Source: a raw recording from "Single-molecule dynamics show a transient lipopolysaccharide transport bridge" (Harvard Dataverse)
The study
The authors film single dye-labelled subunits (LptA, B, C, D or E) of the machinery that carries LPS from the inner to the outer membrane of bacteria (inferred to be live Escherichia coli), under several conditions, by TIRF microscopy, which lights only the side of each cell next to the coverslip.

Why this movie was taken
It is one of several recordings of labelled LptB, the cytoplasmic ATPase of the inner-membrane complex, in cells treated with an LPS-synthesis (LpxC) inhibitor; untreated cells are the control. Subunit and treatment are inferred from file names; tag, dye, compound, dose and duration are unknown. Grey is LptB signal; cell outlines are not shown. Single panel, 150 frames 0.50 s apart (0 to 74.8 s), the start of a 200 s recording; no stimulus during it. It is a spot-rich 30.7 µm crop, 0.080 µm per pixel, lightly smoothed, with a static background subtracted and fixed contrast, so the brightest objects saturate and brightness and counts cannot be compared between movies. No bleach or drift correction. Spots may vanish by bleaching, blinking or leaving the lit zone; some may be dye on the glass.

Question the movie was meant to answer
How long do LptB spots last and how do they move when LPS synthesis is inhibited, compared with untreated cells?

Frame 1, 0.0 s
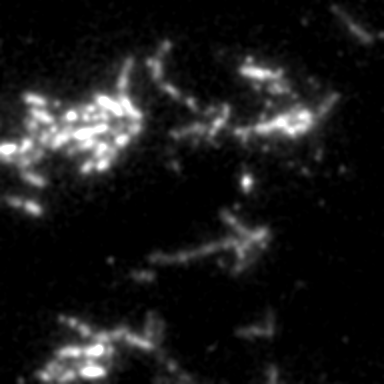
LptB powers LPS export from the cytoplasmic side of the inner membrane. In other work, an LptB dimer sits under LptF and LptG, and its ATP hydrolysis drives LPS out of the membrane through LptC onto a periplasmic LptA bridge, which leads to LptD and LptE in the outer membrane. LptB can therefore be held in place when its complex joins a bridge, diffuse with an inner-membrane complex that is not bridged, or possibly float free in the cytoplasm, too fast to form a sharp spot in half-second frames. LpxC catalyses the committed step of lipid A synthesis, so inhibiting it should starve the machine of cargo. The recording asks whether LptB then stays put for less time or moves more.

At the start, many labelled LptB molecules are still fluorescent. Their signal fills short rods about 2 µm long, crowded into clumps, and fainter lines up to about 9 µm that are probably chains of cells or filaments. Within several rods LptB forms brighter patches, but most overlap too much to count as single molecules. Rods differ in brightness, perhaps through labelling or contact with the glass. The isolated compact bright spot and faint specks between cells could be dye on the glass. A single frame cannot yet separate held from mobile LptB.

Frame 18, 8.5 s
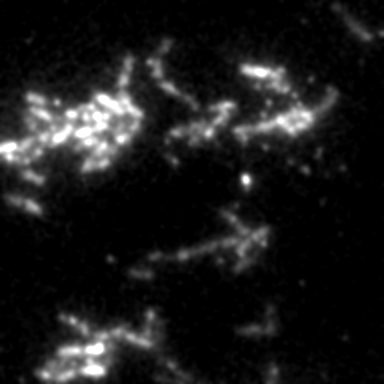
LptB keeps its overall place in these cells over 8.5 s but is redistributed within some of them, which suggests a mixture of lasting and mobile or flickering signal. In the large clump, the long patch at the upper edge persists throughout, and the patch left of centre is strong from 0.5 s on. It looks fainter at 0 s, but all the cells do, because the first frame is dimmer, so its rise need not mean that LptB is gathering there. A patch between them is bright at 1.5 to 4 s, fades by 5.5 to 7 s and brightens again by 8.5 s. The cells themselves barely move.

Such changes over seconds would fit unbridged inner-membrane complexes diffusing and briefly overlapping, but dye blinking or cells rocking in the lit zone could look the same. A lasting patch need not be bridge-held LptB, because different molecules could keep replacing one another there.

Several rods dim slightly, probably through early bleaching, yet too many molecules still overlap to follow one. The isolated bright spot persists, as dye on glass would. Without the untreated control, none of this can be assigned to LpxC inhibition.

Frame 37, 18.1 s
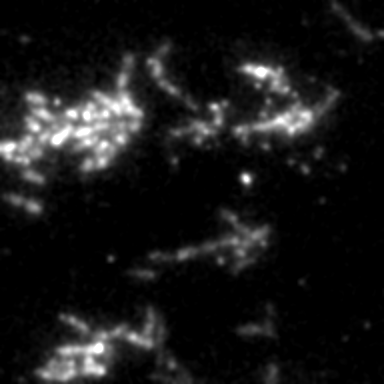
LptB's labelled population is thinning, probably mostly through bleaching, and the signal in the sparser cells is starting to separate into spots. In the small group right of the large clump, a continuous band at 8.5 s breaks into separate spots by 11.5 s. These rearrange at nearly every look and form a short hook by 16.6 to 18.1 s. The neighbouring rods hold their positions, so LptB probably moves within these cells, as diffusing inner-membrane complexes would, although blinking or local rocking of this group could contribute.

In the large clump, the long upper-edge patch I called persistent stays bright to about 15 s, then fades by 16.6 s, so it was long-lived but not permanent. A compact patch near the clump's right edge, brightest around 11.5 s, also dims, while a patch left of centre remains. Bleaching, dispersal or release from a bridge could each end a patch. These are still groups of molecules, so their durations are not LptB dwell times.

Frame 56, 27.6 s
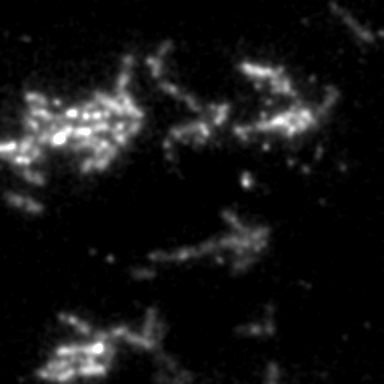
LptB now shows lasting and changing signal side by side within the large clump. The patch left of centre stays bright throughout, now about 27 s old. Just above it, the leftmost spot in a row holds its place, while its neighbours go from two to three, partly merge around 23 s, separate, merge again and weaken by 27.6 s. Surrounding cells keep their positions, so local LptB movement or blinking explains this better than drift. Steady spots would fit LptB anchored in bridged complexes, but also aggregates or immobile unbridged complexes.

The small group to the right loses its hook. The thin, curved tail on its far side, faintly lit since the first seconds, changes too: the spot it carried near its bend gives way by 26 s, and two spots nearer the group take over. LptB could be redistributing along a fixed thin cell, but the tail's faint end also shifts, so a loosely attached cell or membrane fragment may itself be moving. The isolated bright spot has dimmed to about half since the start, while its centre and shape wobble, so it is probably a loosely held cluster or particle rather than a single fixed dye. Bleaching probably continues to thin the signal elsewhere.

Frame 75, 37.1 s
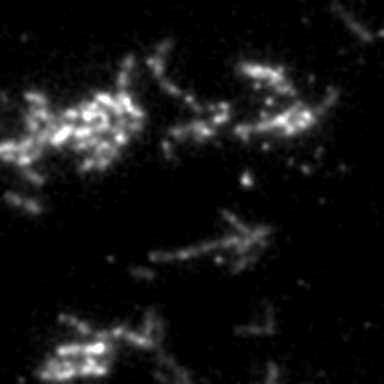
LptB's longer-lasting signal now divides further: one patch endures while a spot that looked equally steady gives way. In the large clump, the patch left of centre is still bright, now about 36 s old, but it changes between compact and elongated, as expected if several LptB molecules share it and rearrange or flicker. The leftmost spot in the row above dims abruptly between 29.6 and 30.6 s and stays dimmer, so I was too quick to class it with the lasting signal. Its neighbours merge and separate, leaving one bright spot with a curved extension by 37.1 s. A small separate spot just beyond this row, steady since 0 s, is lost within about 1 s at 29 s and does not return, as expected when a dye, or a few dyes together, bleach or detach. It lies in a gap between the rods, so it may not be LptB in a cell.

LptB signal also strengthens at the clump's upper edge from about 35 s, and near its right edge by 37.1 s. Bleaching cannot cause gains, so LptB probably moves into these places, or dyes recover from blinking; a slight tilt of cells toward the glass is also possible. The long filament outlines barely shift, arguing against overall drift.

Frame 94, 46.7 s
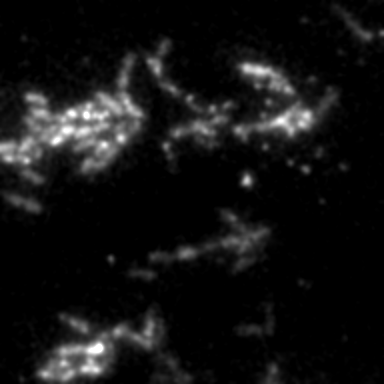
LptB keeps exchanging or flickering within lasting patches. In the large clump, the patch left of centre is now about 46 s old; its bright end shifts along its length, and by 46.7 s it shows two spots. Its long life is therefore probably that of a site or group, not one LptB molecule, though fading between two fixed clusters could look the same.

In the row above, the leftmost spot is bright again at 40.2 to 42.2 s, so its earlier dimming was not simply permanent bleaching of all its dyes: LptB probably returned, another complex arrived, or dyes blinked. The upper-edge gain fades by 46.7 s, after roughly 10 s, while the spot near the right edge holds its place throughout, as anchored or aggregated LptB would.

A small spot beside the long filament fades between about 37 and 39 s. It had flickered between faint and bright since the start, so this loss is not one clean bleaching step; a blinking dye, or a few, would fit. Lying outside the filament, it may be on the glass rather than LptB in a cell.

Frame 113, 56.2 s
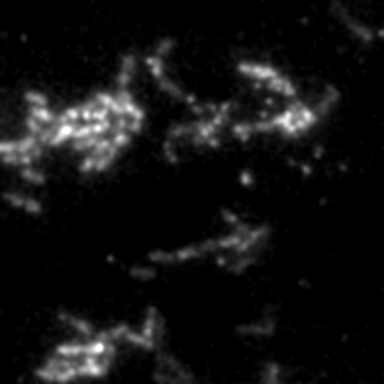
LptB continues to change within neighbouring sites of the large clump while its longest-lived patch persists. That patch, left of centre, is now about 55 s old and still alternates between compact and elongated, ending with its upper part brightest, so it still behaves like a shared site or group.

At the right end of the row above, LptB signal strengthens by 51.2 s, stays bright to 54.7 s, then weakens by 56.2 s. A second spot, less than 1 µm below, is bright at 49.7 s, dims at 51.2 s and recovers by 53.2 s. This could suggest a hop, but both are bright together at 53.2 to 54.7 s and may lie in adjacent cells, so independent diffusion or blinking is likelier.

The spot near the right edge holds its position but weakens by 56.2 s, as gradual bleaching of several anchored or aggregated dyes would produce. By about 50 s the small spot beside the long filament's branched end, lost about 10 s earlier, is bright again in the same place and remains. Return to one fixed point favours a dye recovering from a dark state, perhaps on the glass, though a new LptB molecule reaching the same site could look alike.

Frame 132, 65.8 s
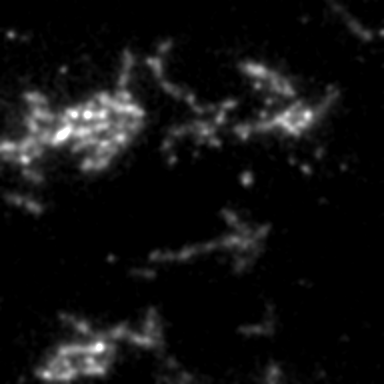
LptB signal becomes more concentrated at several sites in the large clump, even while bleaching probably thins it elsewhere. The patch left of centre, now about 65 s old, swells by 62.8 s and is a bright streak at 64.3 to 65.8 s. In the row above, one spot brightens by 61.2 s and then stays prominent. A site at the clump's lower left that was bright from roughly 17 to 46 s lights up again from 61.2 s. Because neighbouring rods hold position, more LptB may be gathering at these sites, though recovery of dark dyes would look the same.

A spot also appears outside the rods above the clump by 57.2 s, and another, well away from any cell, at 64.5 s. Both stay put and are probably dye or debris landing on the glass or leaving a dark state, so not every gain means LptB recruitment. The spot beside the filament's branched end is lost again by 60.3 s, after about 11 s.

The spot near the clump's right edge is brighter again from 57.7 s, so my gradual-bleaching reading there was premature; flicker or exchange at a lasting site fits better.

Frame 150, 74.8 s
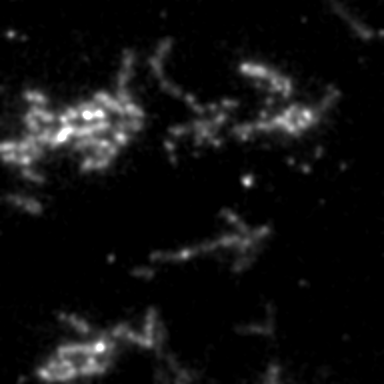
LptB holds its place at a few sites while turning over or flickering at their neighbours. In the large clump, the patch left of centre is now about 74 s old, and the central spot in the row above has stayed bright and in place since 61.2 s. Its left neighbour dims by 67.3 s, whereas its right neighbour strengthens at 68.8 s, dips and returns. The lower-left spot fades from 68.8 s, so the concentration I described there was brief.

A clearer candidate for held LptB lies within the sparser long filament. A place that has been brighter than the filament beside it throughout sharpens into a compact spot by about 69 s and stays put to 74.8 s, while the filament around it keeps fading. Anchoring in a bridged complex would fit, but so would an aggregate or an immobile unbridged complex. The spot outside the rods vanishes by 67.3 s after about 10 s, like a single dye, showing that label probably off the cells can mimic a dwell.

LptB is thus not uniformly mobile in these treated cells, but whether inhibition shortens its dwell needs single-molecule tracks and the untreated control.

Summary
LptB is the ATPase on the cytoplasmic side of the inner membrane. In other work, its ATP hydrolysis drives LPS through LptF, LptG and LptC onto an LptA bridge to the outer membrane, and blocking LpxC in E. coli leads to loss of LptA and LptD, suggesting that bridges fall apart without cargo (PMC8727689). LptB should be held when its complex is bridged and diffuse when it is not, so less LPS might loosen that hold.

At 0 s labelled LptB fills crowded rods and fainter filaments. Signal falls by almost half by 75 s, probably mainly through bleaching, while most cells keep their positions to within about 0.2 µm. In the large clump, the patch left of centre is strong from 0.5 to 74.8 s, changing shape throughout and fading less than the cells around it. Neighbouring spots last about 2 to 30 s, and some return. The small group to its right is remodelled, and its thin tail, present from the start, shifts its spots and its end, so part of it may itself move.

My reading is that lasting LptB sites coexist with mobile or flickering LptB. I cannot say which complexes are bridged.

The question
This movie answers the question partly for the treated cells. LptB signal lasts a minute or more at a few sites: the patch left of centre and a spot at one end of a rod in the lower clump (0 to 74.8 s). Other signal changes within seconds, such as the patch at 1.5 to 8.5 s and the row at 51 to 56 s.

These are lifetimes of sites or groups, limited by bleaching and blinking, so they are not dwell times of single LptB molecules. No continuous LptB path could be followed, so I offer no diffusion rate.

The untreated recordings look different. In two of them LptB shows sharper, more separate spots, and the fine pattern within cells keeps a correlation of only about 0.4 with itself after 50 s, against about 0.8 in four treated fields, this one included. The changing part fades over seconds in both. This need not mean firmer holding after treatment: denser labelling, fast LptB blurring into an even fill, or cell packing could each give a smoother, steadier pattern. Longer or shorter dwell therefore cannot be judged without tracks.

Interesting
1. One place in the long filament stays brighter than its surroundings throughout and sharpens into a compact spot by about 69 s. It could be a preferred LptB site, a fold or a point of closer glass contact. Persistence is fairly sure, the cause is not. Sparse labelling with a membrane dye would test it.

2. The lasting spot in the lower clump lies at a rod's end, perhaps a pole. LptB could be retained or aggregated there. Persistence is fairly sure, polar location is not. Cell outlines, LptD co-imaging and an ATPase-dead or bridge-deficient mutant would help.

3. Thin lines reach about 9 µm, and the right-hand clump shows a ring-like outline from 0 s. Lines of about 9 to 10 µm also occur in untreated cells, and in other work LpxC inhibitors made E. coli shorter and wider (PMC10998244), so these are probably chains and cells packed around gaps rather than a treatment effect. Confidence is moderate. Phase contrast and membrane staining of treated and untreated cells would decide.

